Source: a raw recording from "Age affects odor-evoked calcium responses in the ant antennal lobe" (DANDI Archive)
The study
The authors use volumetric two-photon calcium imaging of the antennal lobe in living clonal raider ants (Ooceraea biroi) to ask whether odour coding differs between young, nurse-like workers (about two weeks old) and older, forager-like workers (about two months old). Ants received five general odorants or two alarm pheromones, at 3% or 48% in paraffin oil, or the solvent.

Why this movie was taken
It is one trial of that collection, not chosen for what it shows. A 60-day-old clonal line B worker received 48% 4-methyl-3-heptanol, an alarm pheromone, triggered from 2.4 to 7.4 s. GCaMP6s reports calcium in Orco-positive olfactory sensory axons in the glomeruli. Right antennal lobe; up is lateral, right is anterior, though the picture may be rotated or mirrored. Top row: mean of 4 planes 25-70 µm deep; bottom row: 85-130 µm. Left: fluorescence, with separate contrast per row; right: dF/F against the first 3 volumes (dark grey no change, brighter a rise, black a fall). 40 volumes, 1.21 s apart, 0-47.18 s; 0.385 µm per pixel. Planes are aligned in x and y only, so depth shifts can cause flicker or mottling, and bleaching can cause slow dimming; glomeruli outside the 8 planes are missed.

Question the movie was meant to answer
Does calcium in this older ant's antennal lobe change around the odour, and if so where, when and in which direction?

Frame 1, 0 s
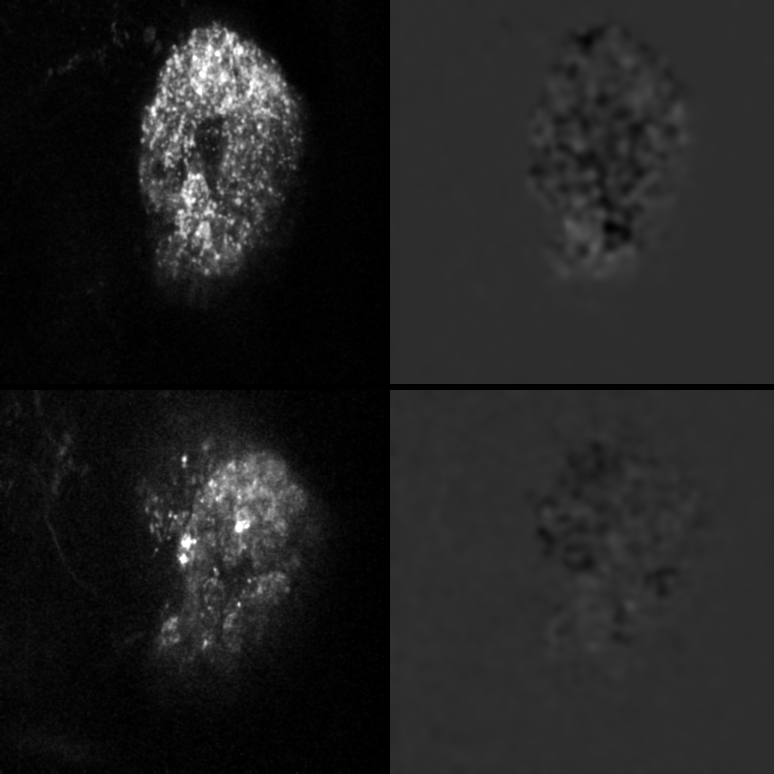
The antennal lobe is the ant's first olfactory relay. Orco-positive sensory neurons in the antenna generally express one receptor type each, and axons sharing a receptor converge on the same glomerulus, where they drive projection neurons and local interneurons. Clonal raider ants have about 500 glomeruli, so an odour's identity can be carried by which of them activate. When odour opens receptor-Orco channels, spikes reach the terminals and calcium enters; GCaMP6s reports this sensory input, not the projection neurons' output. Earlier work in this species found that alarm pheromones activate only a few glomeruli. This trial asks whether an older worker's axons respond to 4-methyl-3-heptanol, and where.

The lobe is now at rest, 2.4 s before the odour trigger. GCaMP6s fills densely packed, punctate terminals in the shallower planes around a dim core, probably a region with few Orco-positive terminals. Deeper, rounded glomerulus-like territories are fainter, and a few spots stay bright, which could reflect dense axons, high indicator or raised resting calcium. The dF/F map shows only fine mottling. A paired rise and fall at the shallow lobe's medial end probably reflects slight tissue movement. Because this volume belongs to the baseline, none of this is an odour response.

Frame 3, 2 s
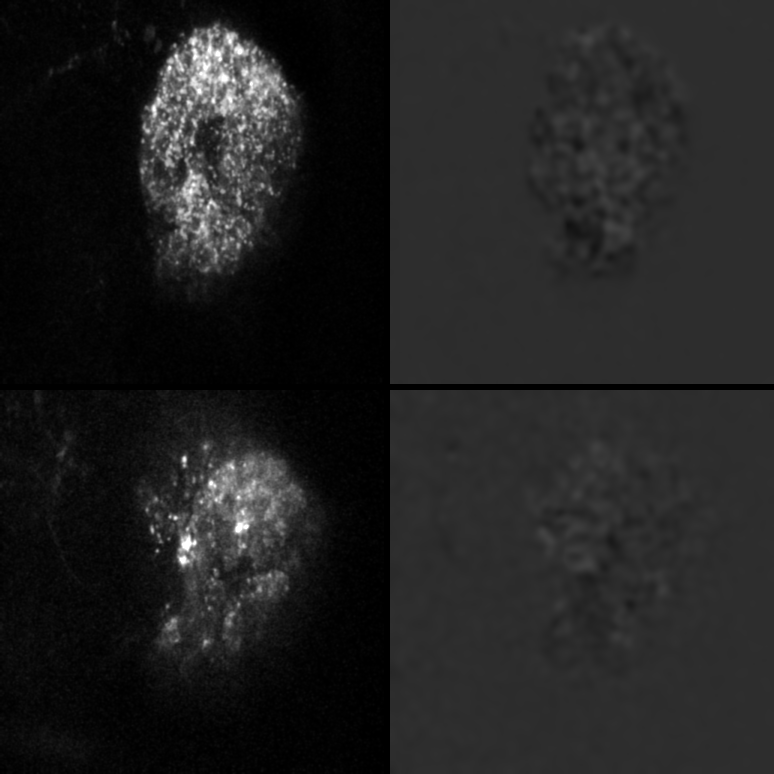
The sensory axons are still at rest as the odour is triggered: no glomerulus-sized territory shows a distinct rise in GCaMP6s signal in either depth range, and the terminals keep their resting pattern. That is expected, because the pheromone still has to reach the antenna, open receptor-Orco channels and send spikes to the lobe before calcium can build up and GCaMP6s, a slow indicator, can brighten.

The paired patches at the shallow lobe's medial end have swapped sign since 0 s, mostly by the second volume. The swap alone proves little, since deviations within the three baseline volumes must roughly cancel. However, the puncta there also look rearranged, and a thin process beside the deeper lobe has faded, so a small depth shift remains likelier than local firing, though spontaneous activity cannot be excluded. A real odour response should therefore be glomerulus-shaped, outlast one volume and exceed this flicker.

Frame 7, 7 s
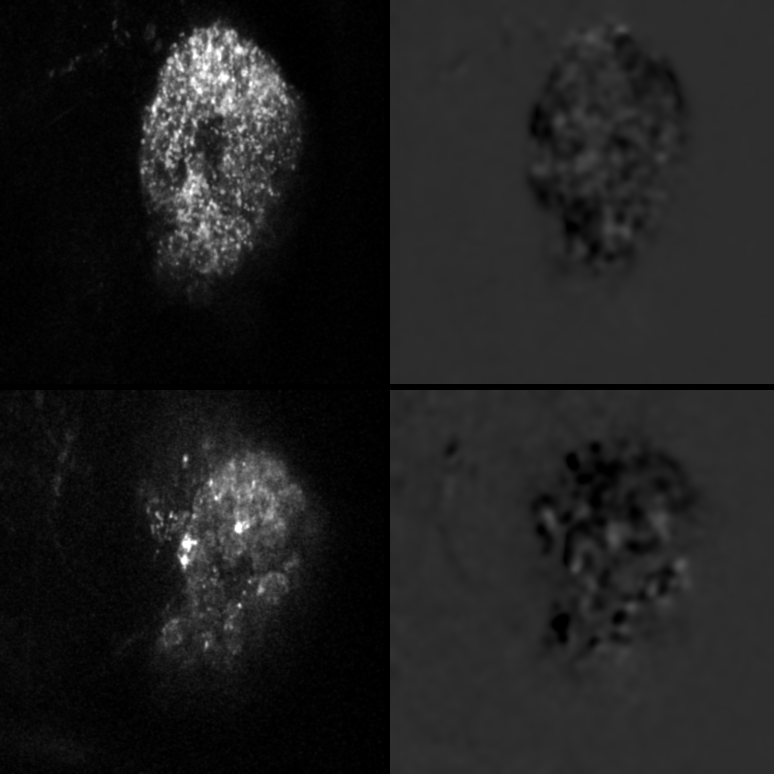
The sensory axons show no clear pheromone-driven calcium rise during the 5 s stimulus, although one site deserves following. At the deeper lobe's anterior margin, a small two-part patch brightens at about 4-5 s and by 6 s stands about 14% above baseline, against a few per cent of flicker before the odour. That timing and place would suit input to one or two glomeruli. However, the lateral axon puncta and the edge of the bright posterior cluster also brighten slightly at 6 s, as a small depth shift would produce, and by 7 s the patch breaks into adjoining rises and falls, strongest at the outer edge. It remains only a candidate.

The largest change comes abruptly in the last volume, when GCaMP6s signal falls across much of the deeper lobe, with small rises interspersed. Inhibition of the sensory neurons or their terminals could lower calcium, but here the anatomy changes too: lateral puncta disappear and rounded, ring-like territories emerge medially. The brain has therefore probably shifted in depth, bringing different glomeruli into the imaged planes. Whether the ant moved in response to the alarm pheromone cannot be told. Shallower terminals show mainly falls along the lobe's edges and medial end, with no distinct glomerular activation.

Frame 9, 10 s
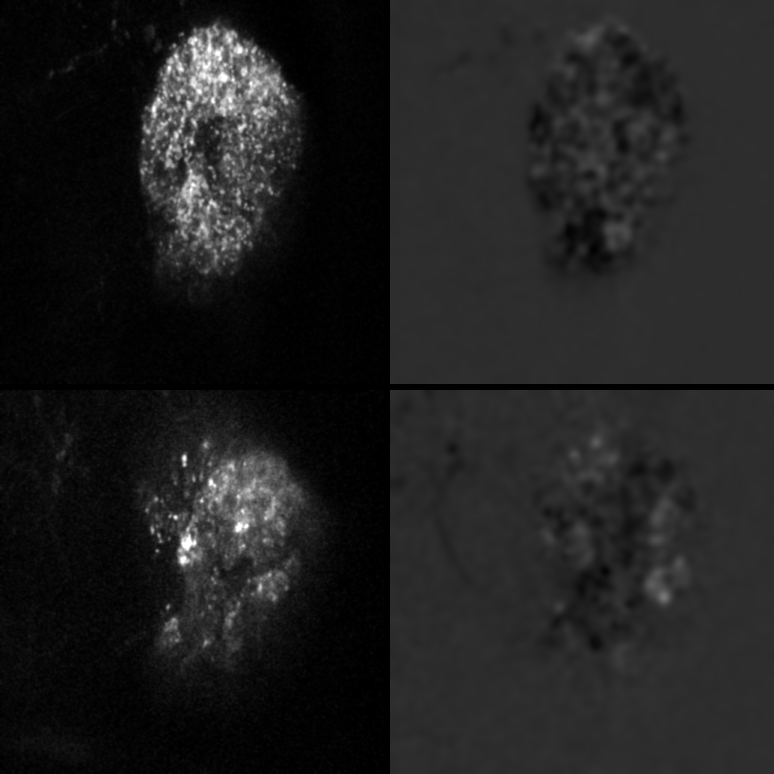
The deeper lobe largely recovers from the displacement seen at 7 s, and a possible pheromone response at its anterior margin becomes easier to read. The shifted anatomy persists through 8 s; by 10 s the lateral puncta are back, the medial rings are less distinct, and the strong GCaMP6s fall has mostly gone. Recovery of structure and signal together supports brain movement over inhibition of the sensory axons.

Near the earlier candidate, mixed rises and falls at 8 s give way to a compact, glomerulus-sized rise of about 40% at 10 s, with a smaller patch beside it at the outer edge, while the terminals there also look brighter. Calcium may therefore have risen in axons of one or two glomeruli, outlasting the odour by about 2.3 s through lingering pheromone or slow indicator decay. Yet a weaker arc of raised signal lies just lateral to it, some lateral puncta exceed baseline and falls remain nearby, so incomplete realignment could contribute; persistence with stable anatomy would strengthen the case. A shallow medial patch also brightens, but it borders a fall in the region that flickered at baseline, making it less convincing.

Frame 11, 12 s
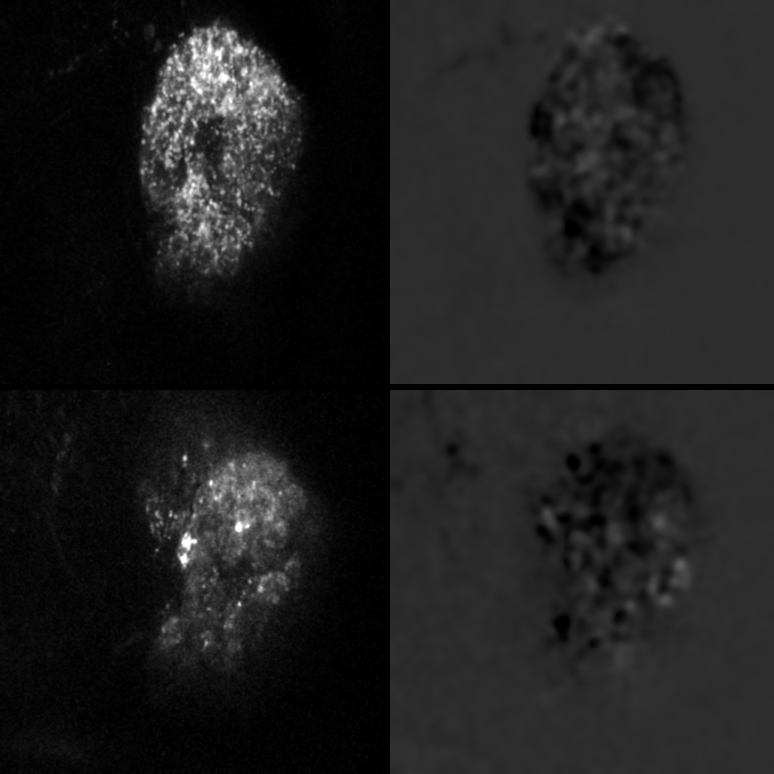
The candidate pheromone response at the deeper lobe's anterior margin rises further at 11 s, but the lobe is still moving, so it gains little support. At 11 s the main patch reaches about 44% above baseline and the neighbouring outer patch stays raised. GCaMP6s also rises at the same time among the lateral puncta, beside the bright posterior axon cluster and in a ring-shaped territory lateral to the candidate, with falls between them. By 12 s, the lateral puncta have dimmed, most of these rises have weakened or become falls, and the medial territories look rounder again, partly repeating the 7 s change. Depth displacement probably explains this reversal better than sensory axons firing and then being inhibited. The recovery seen at 10 s was thus temporary.

The anterior-margin candidate breaks by 12 s into small rises around a fall: the main patch drops to about 12%, while the outer edge keeps about 40%. Some signal therefore remains about 4.7 s after odour offset, so lingering calcium in a few axons is possible. However, its shape changes with the anatomy, so the persistence under stable conditions needed to support a response is missing. The shallow medial rise lasts through 11 s but largely disappears by 12 s as the neighbouring fall changes shape, which also favours movement.

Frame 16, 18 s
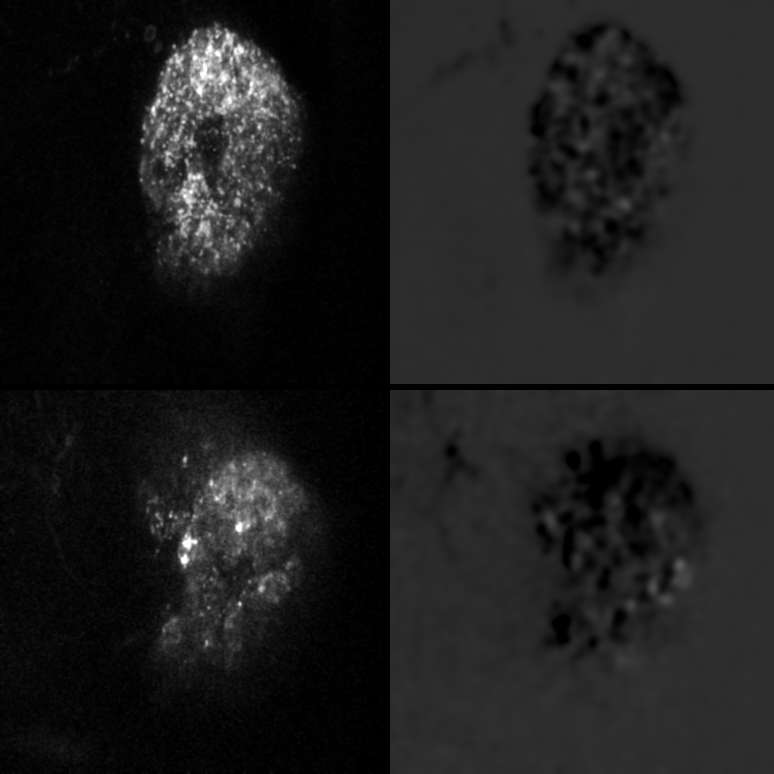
The deeper lobe goes through another displacement, while calcium at the anterior-margin candidate may stay raised. At 13-15 s the widespread GCaMP6s falls weaken and small rises reappear among the lateral puncta. From 16 s this reverses, and by 18 s the lateral half is strongly reduced, with the mottled pattern seen at 12 s. The shallower terminals now also show falls around most of the lobe's rim, and their dim core stands out more clearly, so both depths probably shifted. Repeated swings long after odour offset suit movement better than inhibition of the sensory axons; bleaching is too slow and one-directional.

The anterior-margin rise persists through both states to nearly 11 s after offset, but its shape follows them: about 30% in the main patch at 13-15 s, then strongest at the outer edge, with the main patch near 10%, at 16-18 s. Lingering pheromone could sustain such input. However, a thin process on the lobe's opposite, posterior side has stayed below its starting brightness, suggesting some lasting displacement from baseline, which could equally hold a brighter glomerulus in view.

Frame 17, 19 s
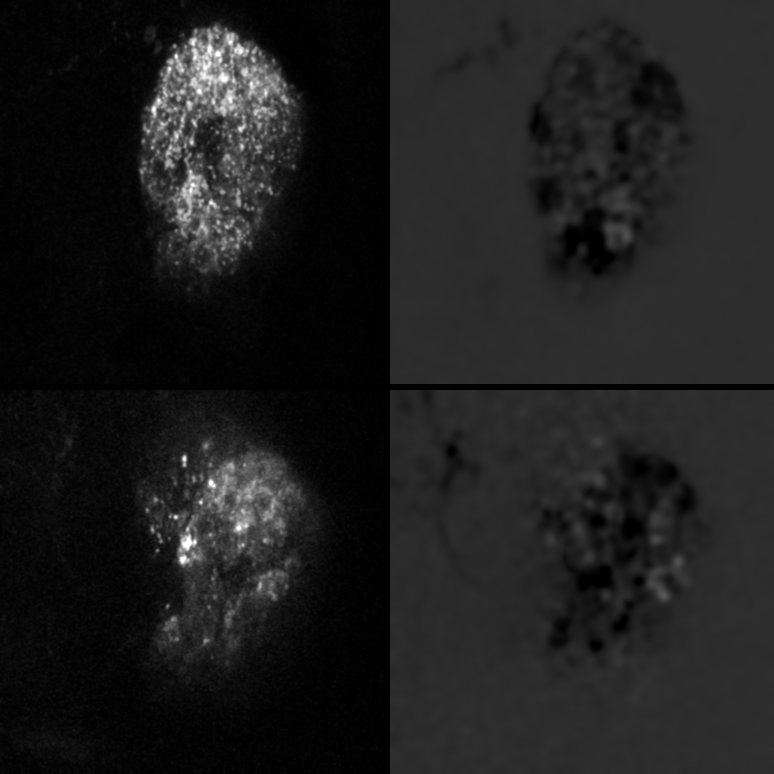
The deeper lobe swings back towards its baseline position within one volume, about 12 s after odour offset. The lateral axon puncta lost at 18 s reappear, and the broad GCaMP6s fall there gives way to weak mixed changes, leaving falls mainly along the anterolateral rim and in scattered medial patches. Such abrupt recovery of structure and signal again fits brain movement better than sensory axons being released from inhibition.

The shallower terminals change too: falls ease over most of the lobe, while the paired medial rise and fall seen around 10-11 s returns. Its link with this recovered state suggests that it tracks position rather than pheromone input.

The anterior-margin rise persists but spreads medially and becomes patchier. Prolonged calcium in a few axons remains possible, but unproven.

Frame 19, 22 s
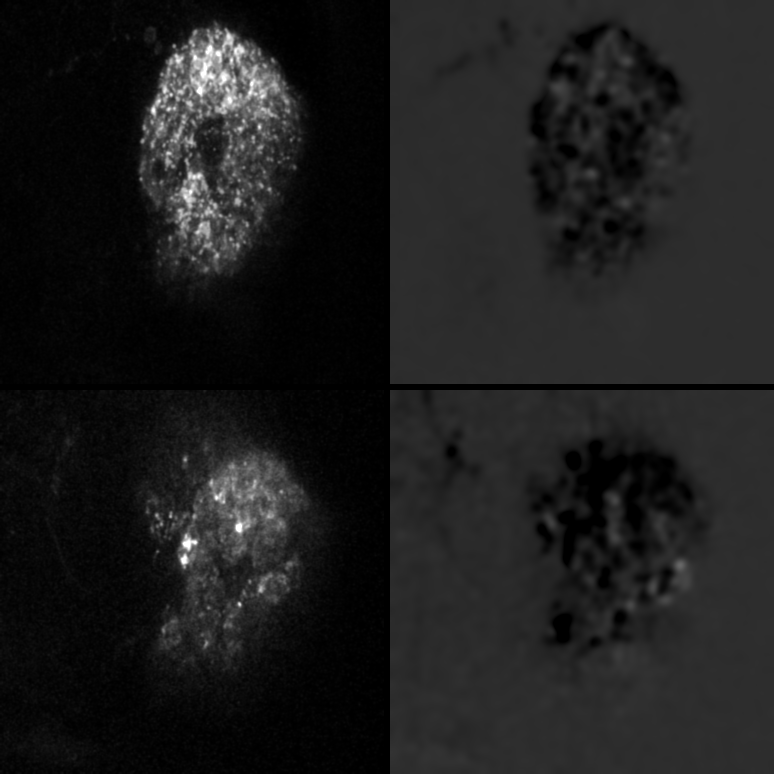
The deeper lobe holds near its baseline position through 21 s, then is abruptly displaced again by 22 s, much as at 7, 12 and 16-18 s. The lateral axon puncta dim as GCaMP6s falls across the lateral half, replacing the small rises strongest there at 21 s. At the same time the shallower terminals darken around the rim, the dim core sharpens, and the paired medial rise and fall breaks up into mottling. A thin process outside the deeper lobe, on its posterior side, becomes visible again, so structures beyond the terminals change too. This fits a depth shift better than inhibition of sensory axons. The recurrence suggests repeated body or gut movements, though their source is unseen.

The anterior-margin rise survives at 21 s, but by 22 s its brightest part lies at the outer edge, with falls beside it. Lingering calcium 14 s after offset remains possible, but this dependence on position weakens the case for a pheromone response.

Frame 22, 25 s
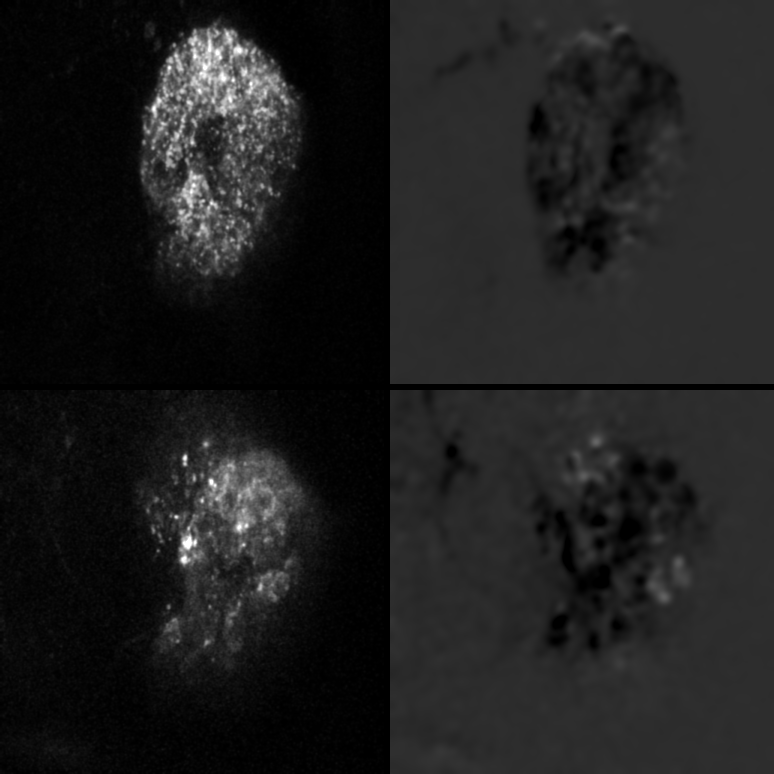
The deeper lobe stays displaced through 24 s, then swings back within one volume by 25 s. During displacement, GCaMP6s stays low laterally while small rises strengthen among the central and medial territories. At 25 s those rises fade and the lateral axon puncta return, some above baseline, as the thin posterior process fades again. The shallower terminals change in step: at 23-24 s they show widespread mottled falls with a broad rise along the anterior rim, and at 25 s both ease and the medial fall returns. Gain and loss of whole structures at both depths again favour brain movement over release from inhibition. Residual falls show that the return to baseline is incomplete.

The anterior-margin candidate contracts at 23-24 s to one small spot at the outer edge. That spot is very bright, nearly double its low resting level, while the main patch falls to or below baseline. At 25 s it reappears as two adjacent patches, where a rounded terminal territory is also clearer. About 18 s after offset, slow GCaMP6s decay alone is an unlikely explanation. Lingering pheromone could still sustain input to one or two glomeruli, but the spot's peak and collapse within the same swing as the anatomy fit a brighter structure moving through the imaged planes better.

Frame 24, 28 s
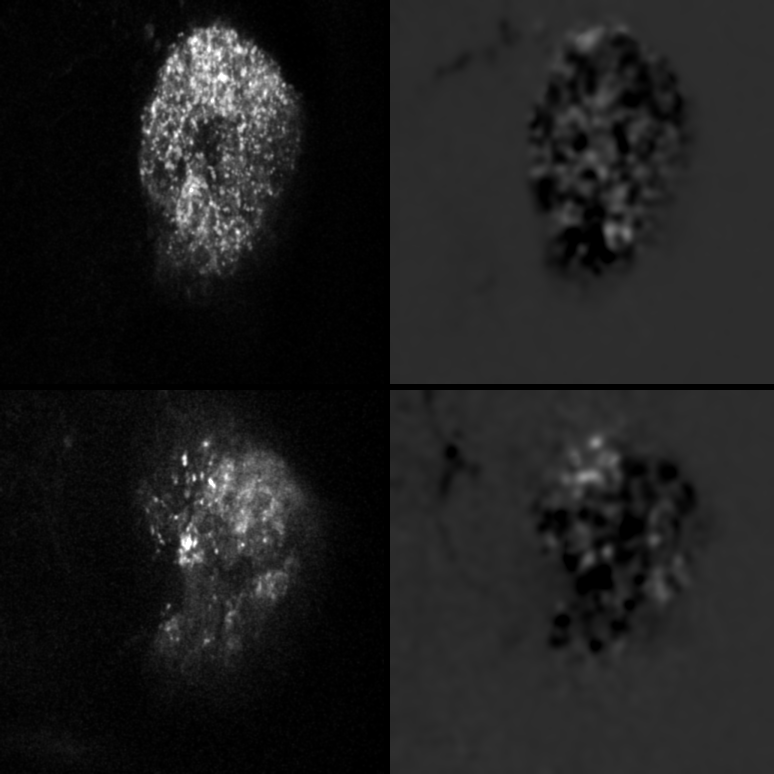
The sensory axons show no new glomerulus-shaped activation about 20 s after odour offset; instead, the two depths stop changing in step. By 27 s the shallower terminals break into fine, interleaved GCaMP6s rises and falls across the whole lobe, which persist at 28 s as the puncta rearrange. The medial fall deepens beside a strengthening small rise. Such fine-grained, opposite-signed change fits terminals moving through the imaged planes better than many glomeruli being activated and inhibited together.

The deeper lobe remains closer to its 25 s position: the lateral puncta stay visible, with stronger rises among them, and the thin posterior process remains missing. The brain has therefore probably tilted, deformed or moved further along the same path, rather than repeating the 22-24 s displacement.

At the anterior margin, the two candidate patches weaken and become diffuse, while faint rises appear more laterally. Falling calcium could contribute, but a central bright spot also dims and nearby territories blur, so movement remains a sufficient explanation.

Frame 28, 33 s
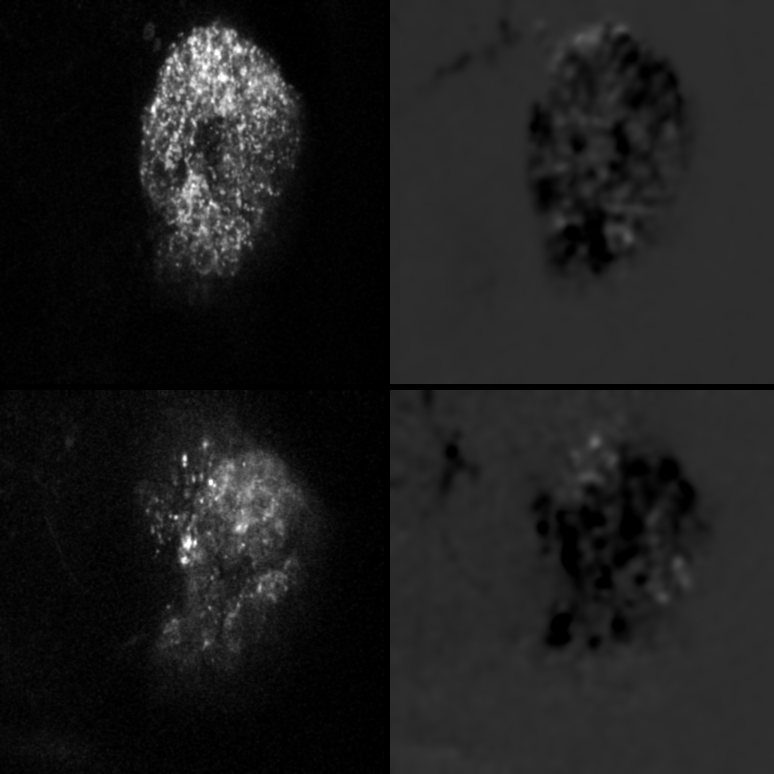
The deeper lobe holds still through 29 s, then drifts gradually over the next three volumes instead of swinging within one, and no new glomerulus activates about 25 s after odour offset. GCaMP6s rises among the lateral axon puncta peak at about 23% at 29 s and fade to about 7% by 33 s, while falls deepen and merge beside the bright posterior cluster. Declining calcium could explain the lateral fading alone, but a rounded medial territory gains a clearer outline and a thin posterior process re-emerges, so slow displacement is more likely. The shallower lobe agrees: its mottling is strongest at 29 s and then weakens, its dim core enlarges and its medial puncta rearrange. The lateral puncta remain visible, so this is probably a position between those at 25 s and 22-24 s.

At the anterior margin, the diffuse candidate shrinks to weak spots near the outer edge, about 10% above baseline. They lie close to the remnant seen at 24 s but are far fainter. Falling input to one or two glomeruli remains possible, but a change of shape as the anatomy shifts again weakens the case for a pheromone response.

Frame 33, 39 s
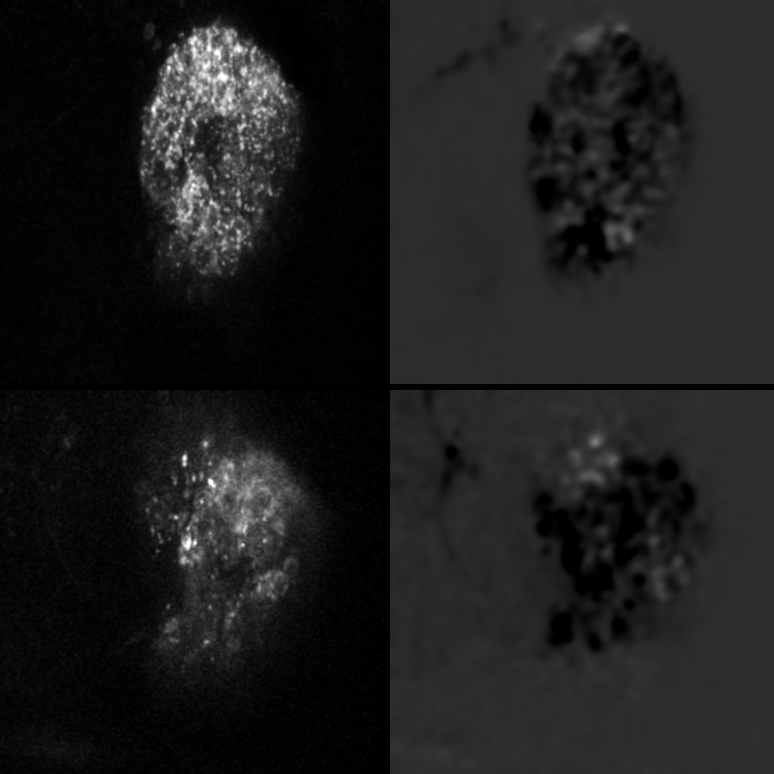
The sensory axons show no new pheromone-like activation up to about 31 s after odour offset, and the brain now moves less than before. The deeper lobe stays near one position instead of swinging widely: the lateral axon puncta remain visible, with small GCaMP6s rises among them that peak at 35 s and partly ease, while falls persist along the anterolateral rim and beside the bright posterior cluster. The thin posterior process fades again, suggesting a small return towards the 25 s position.

The shallower terminals break into strong, fine, interleaved rises and falls across the whole lobe at 36 s, then recover by 38 s. That one-volume, opposite-signed pattern fits a brief jerk rather than synchronized activation and inhibition of many glomeruli. The paired medial rise and fall outlasts it, as expected if the lobe remains offset from baseline.

At the anterior margin, the two weak spots broaden into faint patches as a rounded territory there becomes clearer, again linking the candidate's shape to position. Late input is possible, but no better supported.

